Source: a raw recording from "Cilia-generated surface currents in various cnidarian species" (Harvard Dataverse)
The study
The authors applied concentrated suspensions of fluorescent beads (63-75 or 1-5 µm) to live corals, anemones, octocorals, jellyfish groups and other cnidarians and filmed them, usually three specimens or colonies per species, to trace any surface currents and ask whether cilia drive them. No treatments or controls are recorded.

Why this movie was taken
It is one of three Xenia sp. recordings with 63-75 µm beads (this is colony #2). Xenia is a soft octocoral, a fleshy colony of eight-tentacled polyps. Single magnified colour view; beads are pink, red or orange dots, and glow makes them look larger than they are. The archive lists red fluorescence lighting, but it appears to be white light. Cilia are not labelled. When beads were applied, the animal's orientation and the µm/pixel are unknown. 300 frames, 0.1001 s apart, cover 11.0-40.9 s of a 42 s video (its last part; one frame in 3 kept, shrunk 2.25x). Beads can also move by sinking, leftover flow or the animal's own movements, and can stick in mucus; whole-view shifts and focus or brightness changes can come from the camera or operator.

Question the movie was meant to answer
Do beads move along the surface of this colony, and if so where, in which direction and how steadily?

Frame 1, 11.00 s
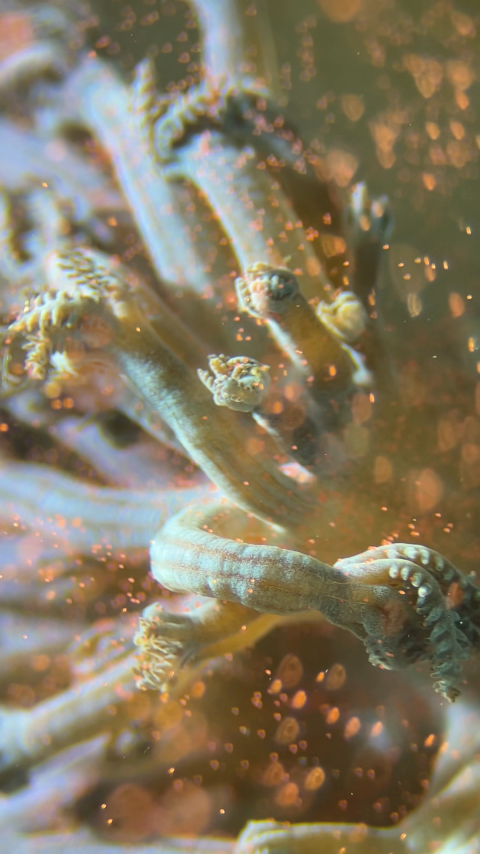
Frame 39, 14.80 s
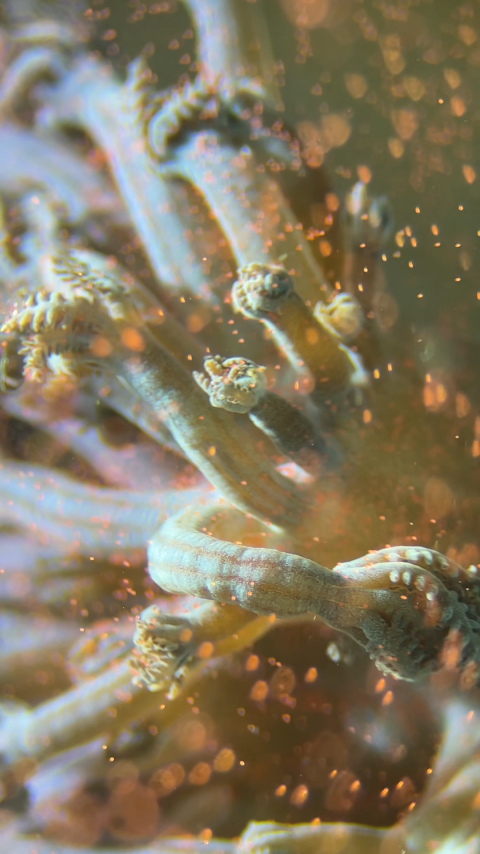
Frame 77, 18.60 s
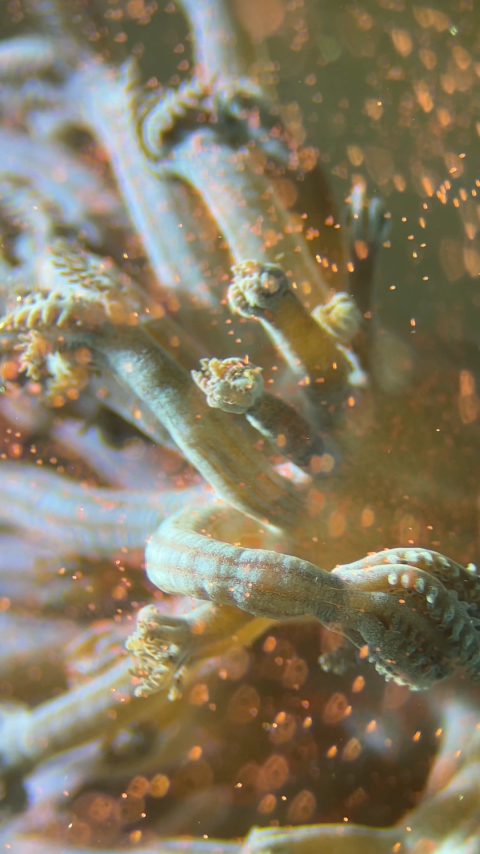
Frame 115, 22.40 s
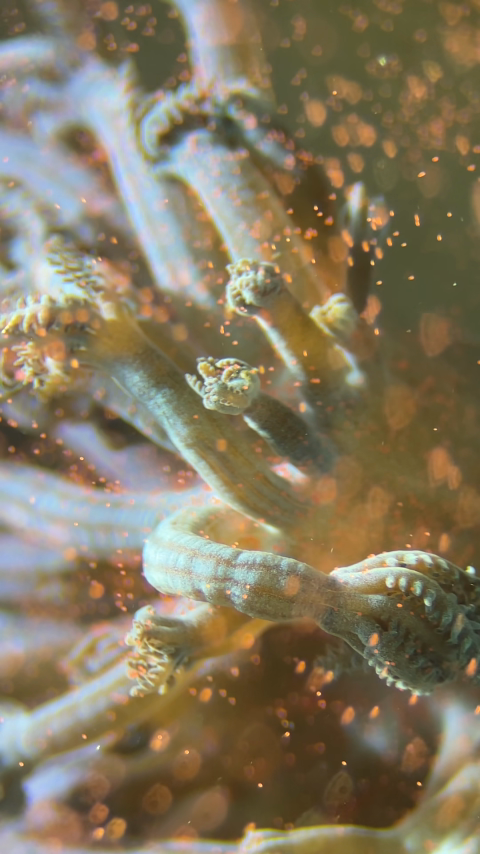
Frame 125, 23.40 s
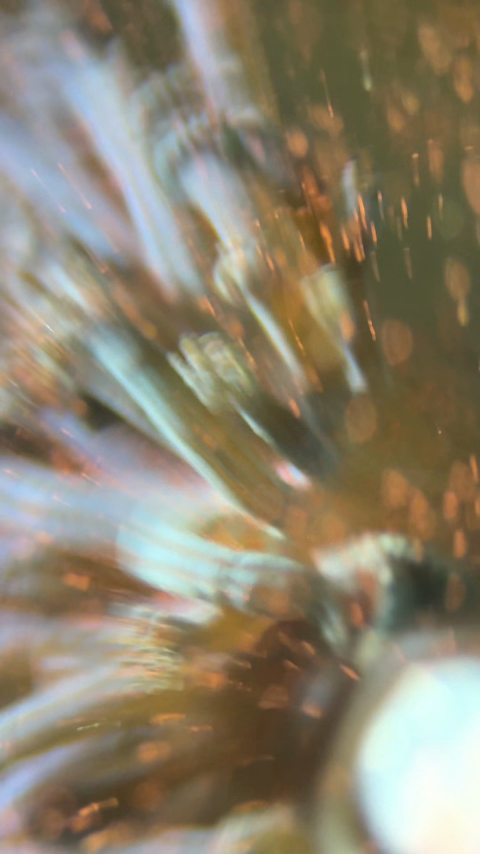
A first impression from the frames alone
Inward flow returns after the jets had replaced it, suggesting a persistent driver. The frames show beads moving toward the colony before dosing, mostly rising past the columns after the jets, then moving inward again by 36.6-40.9 s at about a third of the earlier speed. Purely leftover motion should fade after being overwritten, not recover its earlier direction. Inference: something keeps drawing water in, such as the summed pulsing of many crowns, lamp-driven convection, tank circulation or cilia. A jet recirculating in a closed vessel could also turn back, and different depth layers may have been compared.

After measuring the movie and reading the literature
Water drifts back toward coral after jets
After pipette jets reversed the drift of beads beside a pulsing soft coral, the drift toward the colony came back within 15 seconds in both recordings of what looks like one colony, but no control shows whether stirred-up dish water or a steady driver such as the animal causes it.

Xenia is a soft coral whose polyps pulse, so water drawn back toward a colony after a disturbance would matter. The first reader saw such a return. It is real, and stronger than described; its cause is not settled, because no undosed stretch, relaxed colony or dummy was filmed in the movies opened.

Seen. In open water right of the upper columns, beads first moved toward the colony at about 20 px/s and slowed to about 10 over 11 s. Pipette jets (frames 125-147) reversed them to about 8 px/s outward and up the image. The sign changed back near 32 s and inflow reached about 12 px/s at the end, still rising. Within single compact-bead tracks, 34 of 34 slow before dosing and 16 of 18 speed up late. Scene drift is far too slow to explain this. Inflow also returned in movie #1, so 2 of 2 filmed dosings, but #1 appears to show the same colony: two recordings, one apparent colony. Movie #3 could not be tested.

For leftover stirring: the early flow in #2 faded without any filmed event, and in #1 inflow overshot to about 11 px/s at 10-17 s after dosing and then fell at the same place to 7.6 and 5.9; 28 of 34 tracks slow at frames 150-210. A constant driver alone does not do that. The paper describes 1-2 cm of water in a small container, where eddies may last tens of seconds (my estimate).

Against it: in #1 the decline stops. Over its last 10 s inflow holds near 7 px/s and total speed rises slightly at one place; only 7 of 24 late tracks lose speed. The pooled curves exaggerated the decline because beads left the fast region. A full rise and decline is seen in 1 of 2 recordings only. A slow eddy or a steady driver could both give a plateau.

Pulsing is untested. Open-water speed showed no coupling to the foreground crown in 0 of 4 tests, but the control beside that crown passed only 1 of 4.

Could the processing create it? Excerpting hides what happened before 11 s and after 40.9 s, which matters for the decay argument. Projection merges depths and hides vertical motion. Averaging affected the size of the decline in #1, but within-track reversal and acceleration are not averaging products.

Nearest paper opened: PMC12377810, inflow to single Xenia polyps; colony-scale flow is presumed there. The source paper reports no Xenia surface currents and, in passages read, does not mention this flow.

I judge dosing-driven circulation the best single explanation (0.48), constant drivers together 0.45.

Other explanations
A constant driver, alone or under a transient (0.45 in all, split below); the #1 plateau at about 7 px/s inward for some 10 s, and similar late direction in both recordings, favour it.
Pulsing crowns (about 0.2). For: crowns move rhythmically (about 0.3 Hz foreground crown); single Xenia polyps draw water in (PMC12377810). Against: no significant coupling of open-water speed to the foreground crown (p 0.33-0.74, 0 of 4 tests), though beads beside that crown gave only 1 of 4 under 0.05 (p 0.01, uncorrected), so the positive control is weak and the null excludes little.
Lamp convection or tank circulation (about 0.25). For: constant direction and floor. Untested: no pump, inlet or temperature visible; the Methods mention provided water current during acclimation. None of these alone explains the halving in #2.
Surface cilia (about 0.02): flow is in open water; source paper reports no surface currents in Xenia and no external cilia in six other octocorals (Xenia not listed as stained).
Drift of view (about 0.01). Depth mix-up or other (about 0.04): compact beads alone show it, within tracks.

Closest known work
PMC12377810 (opened in passages), nearest: PIV of incoming flow to single pulsating Xenia umbellata polyps. Same: genus, water drawn toward the animal. Different: single polyps over the pulse; colony scale only presumed; passages read contain no recovery after a jet. What is left as new: only the measured return of flow beside a colony after dosing, cause unknown.
PMC13111671 (opened in passages): source paper; same videos, asks about surface currents, reports none in Xenia.
PMC7979157 (opened in passages): asks whether tracer flow is an injection artefact, in mouse brain; same logic, different system, concludes it is not.
PMC10038146 (abstract opening only): recirculation downstream of gorgonians in ambient flow.
No search result described this reversal.

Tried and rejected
My first version said inflow in #1 halves; the matched-place check showed part of that is a change of sampled position, and I lowered the jet explanation from 0.62 to 0.48 and changed 'not supported' to 'cannot tell'. Scene drift as cause. Depth mixing as sole cause. Asymptote of the early decay: unidentifiable. Pulse coupling: raw maximal correlations 0.36 vs 0.66 looked persuasive, but phase-randomised surrogates make the open-water value null and the control marginal. #3 as independent repeat. A cv2 import failed, no effect.

